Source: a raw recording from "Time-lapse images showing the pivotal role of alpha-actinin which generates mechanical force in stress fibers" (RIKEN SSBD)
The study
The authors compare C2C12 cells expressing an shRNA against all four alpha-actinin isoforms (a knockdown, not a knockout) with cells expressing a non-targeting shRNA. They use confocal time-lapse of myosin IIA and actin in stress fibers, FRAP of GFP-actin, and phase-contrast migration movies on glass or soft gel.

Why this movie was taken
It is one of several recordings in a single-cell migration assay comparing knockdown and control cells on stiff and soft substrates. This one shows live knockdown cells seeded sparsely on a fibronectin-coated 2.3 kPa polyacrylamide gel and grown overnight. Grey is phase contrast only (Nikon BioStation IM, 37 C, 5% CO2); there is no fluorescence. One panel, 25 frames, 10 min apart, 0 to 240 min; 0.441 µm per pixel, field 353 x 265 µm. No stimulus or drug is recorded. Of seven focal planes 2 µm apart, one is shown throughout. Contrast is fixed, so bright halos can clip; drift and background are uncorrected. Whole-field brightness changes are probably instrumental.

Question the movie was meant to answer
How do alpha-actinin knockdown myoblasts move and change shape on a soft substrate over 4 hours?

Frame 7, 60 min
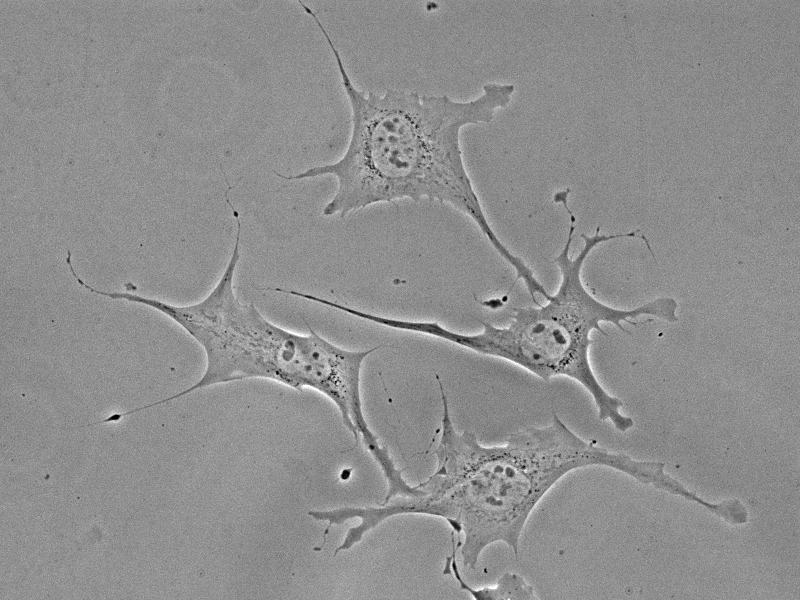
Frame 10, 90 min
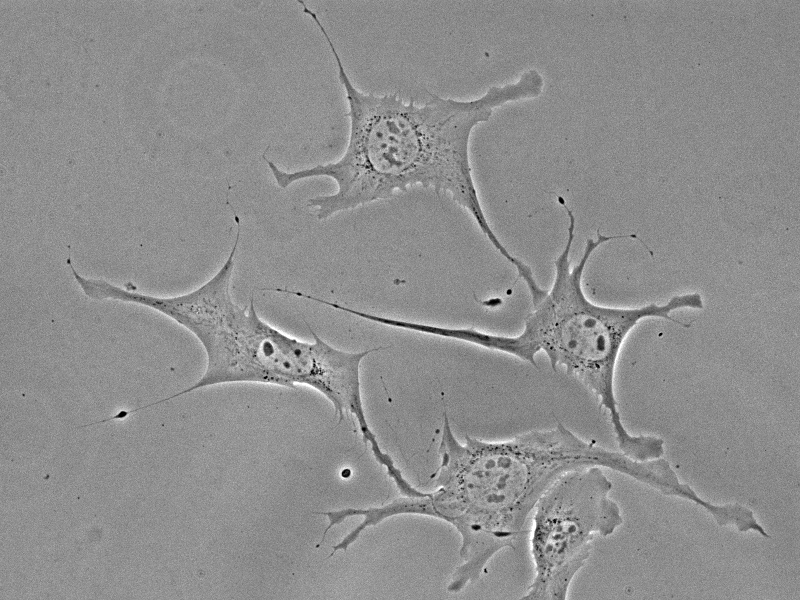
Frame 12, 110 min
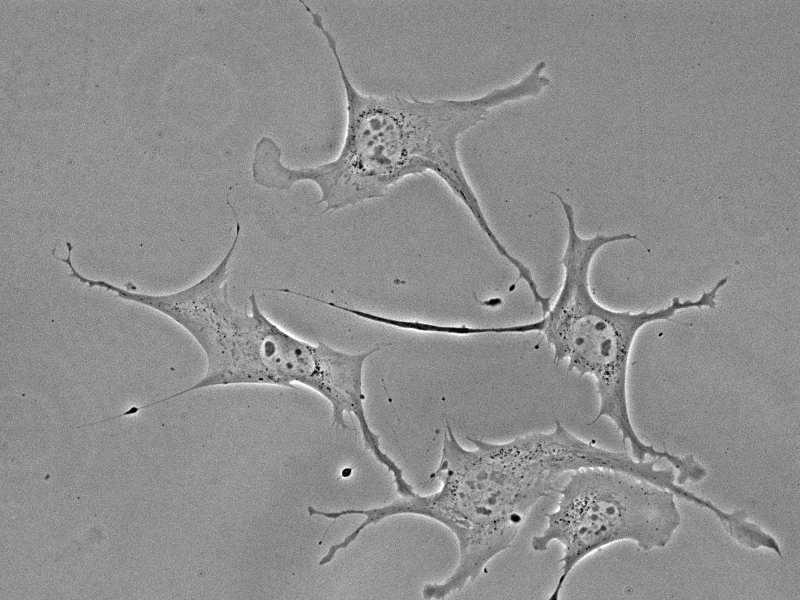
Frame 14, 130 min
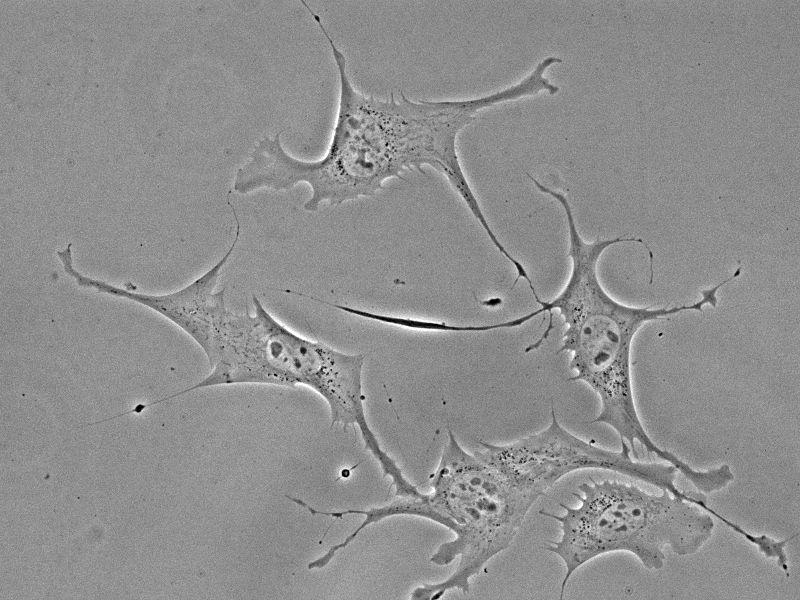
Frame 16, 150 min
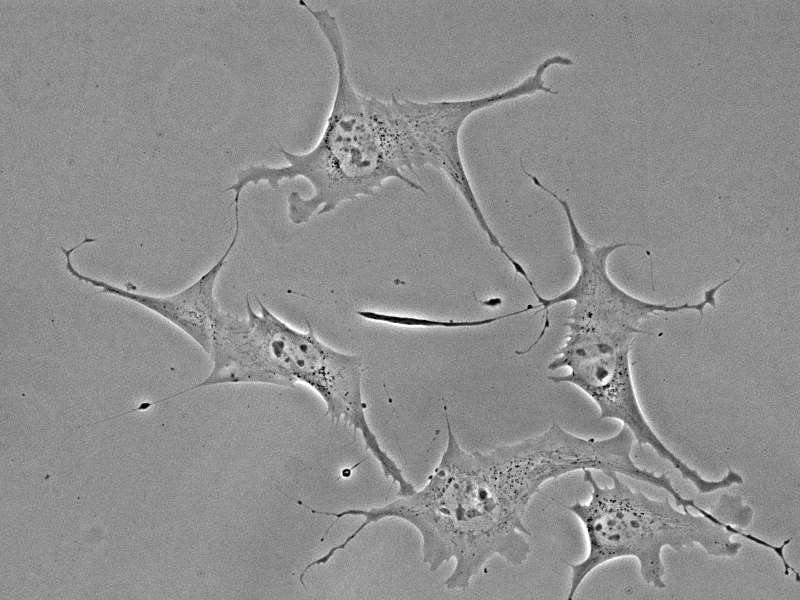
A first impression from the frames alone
The nucleus turns mostly one way, by well over 90 degrees, fastest as the body breaks away from its tail. Seen: three large nucleoli, one elongated, act as landmarks. At 40-50 min two lie on the upper side and one below. By 70-90 min the triangle has turned clockwise as displayed, with the elongated nucleolus moving from upper right to right and then lower right. It keeps drifting the same way with small reversals, and by 230-240 min the pattern has turned by roughly 150 degrees (estimated by eye). The notes track only nuclear translation. Known: adherent cells can rotate nuclei through dynein-microtubule or actomyosin torque, and stress fibers over the nucleus can restrain rotation. Inference: weaker dorsal actin bundles after knockdown, or unbalanced pulling between tail and arms, may allow sustained rotation. The fastest turn coincides with the 50-90 min burst, so the same off-centre pull may drive both. No control rotation is available here.

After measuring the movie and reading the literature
Nucleus turns half a circle inside crawling cell
In one muscle precursor cell depleted of the actin crosslinker alpha-actinin, the nucleus turned about 175 degrees in four hours while the cell's arms kept roughly the same directions; 7 of 12 tracked nuclei in depleted cells turned more than 60 degrees, but so did 1 of 5 in control cells, so the depletion cannot be named as the cause.

The tests that would link this rotation to alpha-actinin either failed or cannot be run here. Rotation rates in knockdown and control nuclei do not differ significantly (p = 0.13 using the full control track, 0.15 in matched 70-minute windows), and there is no rescue, actin or centrosome channel. What remains is a well-measured behaviour of unknown cause.

The nucleus of the middle cell really turns. Its three nucleoli can be followed in all 25 frames. Fitting the triangle gives 175 degrees clockwise, as displayed, in four hours, and 154 over the interval the first reader watched. The triangle keeps roughly its size and never flips, so nucleoli did not swap or tumble. A separate tracker gave 164 degrees. The cell's arms keep roughly their directions by eye, so the nucleus turned within the cell. One focal plane is shown throughout, so projection or plane switching cannot explain it.

Two details of the reader's account do not hold. There is a 32-degree reversal between 130 and 180 min. And the turn is not uniquely tied to the break from the tail: a second burst at 110-130 min is as large as the one at 50-70 min, and rotation does not track nuclear displacement.

Seven of 12 tracked knockdown nuclei, in three of four knockdown movies, turned more than 60 degrees. Five did not. One of five control nuclei also did: a daughter cell turned 106 degrees in 160 min while respreading, though its early track is weak. Four controls turned 14 degrees or less, mostly over short tracks. Averaged by movie, one control movie exceeds every knockdown movie.

I expected narrow cells to hold their nuclei still. Measured across 17 nuclei, width at the nucleus did not predict rotation (Spearman 0.09, p = 0.73). Knockdown cells were wider, so shape remains a confounder without being an explanation.

Six of the seven large knockdown rotations were clockwise. Mirroring the images reversed the sign in five of five cells, so the tracker is not biased, but six of seven is not significant and image handedness is unrecorded.

Persistent nuclear rotation is known: unmodified Caco-2 nuclei rotate at about 50 degrees per hour, driven by dorsal actomyosin (PMC12387757), close to the fastest cells here. Knockdown of alpha-actinin-1 alone does not reverse fibroblast chirality (PMC9922260). The probable source paper could not be read, and its group's review mentions changed nuclear shape and position (PMC11347286). What is left as new is a description in myoblasts on a soft gel. A blinded, shape-matched comparison with rescue would decide whether alpha-actinin matters.

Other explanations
(1) Alpha-actinin loss releases the nucleus. The tests needed are a condition difference, matched cells and rescue. The first came out non-significant: |rate| p=0.09 with the control daughter counted late, p=0.13 with its whole track; 70-min matched windows p=0.15 (11 vs 5 nuclei). Nuclei share movies, so even these p values are optimistic; movie means overlap. Matching and rescue cannot be run here. About 15%.
(2) Handed (chiral) drive, compatible with the others: 6 of 7 large knockdown rotations and the 1 large control one are clockwise as displayed. The mirror test reversed sign in 5 of 5 cells, so the tracker is not handed. Against: 6/7 gives two-sided sign-test p=0.125 (by hand), one is counterclockwise, image handedness is unrecorded. About 20%.
(3) Cell narrowness or confinement sets the rate: not supported. Knockdown cells were wider at the nucleus (18.5 vs 13.7 um, p=0.04, not independent), so shape still confounds the comparison. About 10%.
(4) Tail release supplies the torque: no correlation with displacement, an equal second burst, rotation continues to 240 min. About 7%.
(5) Whole-cell turning: probably contributes in the respreading control daughter; in the middle cell arms stay put by eye. About 5%.
(6) Artefact: under 2%, see observation details.

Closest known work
Nearest: PMC12387757 (opened in passages). Isolated Caco-2 nuclei rotate clockwise from above at ~50 deg/h for >8 h, driven by dorsal actomyosin. Same: landmark-tracked persistent rotation, similar rate (44-51 deg/h in the five fastest knockdown nuclei here). Differs: epithelial, circular cells on glass, migratory cells excluded, no crosslinker depletion. Left as new: only a description in myoblasts on a soft gel, mostly knockdown.
PMC9922260 (opened in passages): alpha-actinin1 overexpression reverses fibroblast actin chirality; alpha-actinin1 knockdown alone does not change direction. Differs: one isoform, actin tilt in patterned cells.
PMC10942803 (opened in passages): C2C12 chirality and organelle position, counterclockwise on rings, clockwise with Latrunculin A. Differs: no measured nuclear rotation found in passages read, no knockdown.
PMC11347286 (opened in passages): source group's review; nuclear shape and position after depletion.
PMC3972233 (abstract only): back-and-forth nuclear movement in patterned glioma cells; translation, not rotation.

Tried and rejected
Cell narrowness as the explanation: tested, not supported. Knockdown-versus-control difference: three comparisons, p=0.09, 0.13, 0.15; not claimed. Tail-release timing: not supported. Handedness: not significant. Granules circulating with the nucleus: automated angle was noise (vector strength mostly <0.3); by eye granules lie right early and left late, route unclear. First tracks of the left cell sat off the nucleus and were redone; the final one is cut at frame 23. Bottom cell after frame 14 discarded (tracker left nucleus). KD_4 third cell kept for 40 min only; KD_14 mother discarded. NT_3 first early track off-centre, redone backwards from frame 13.

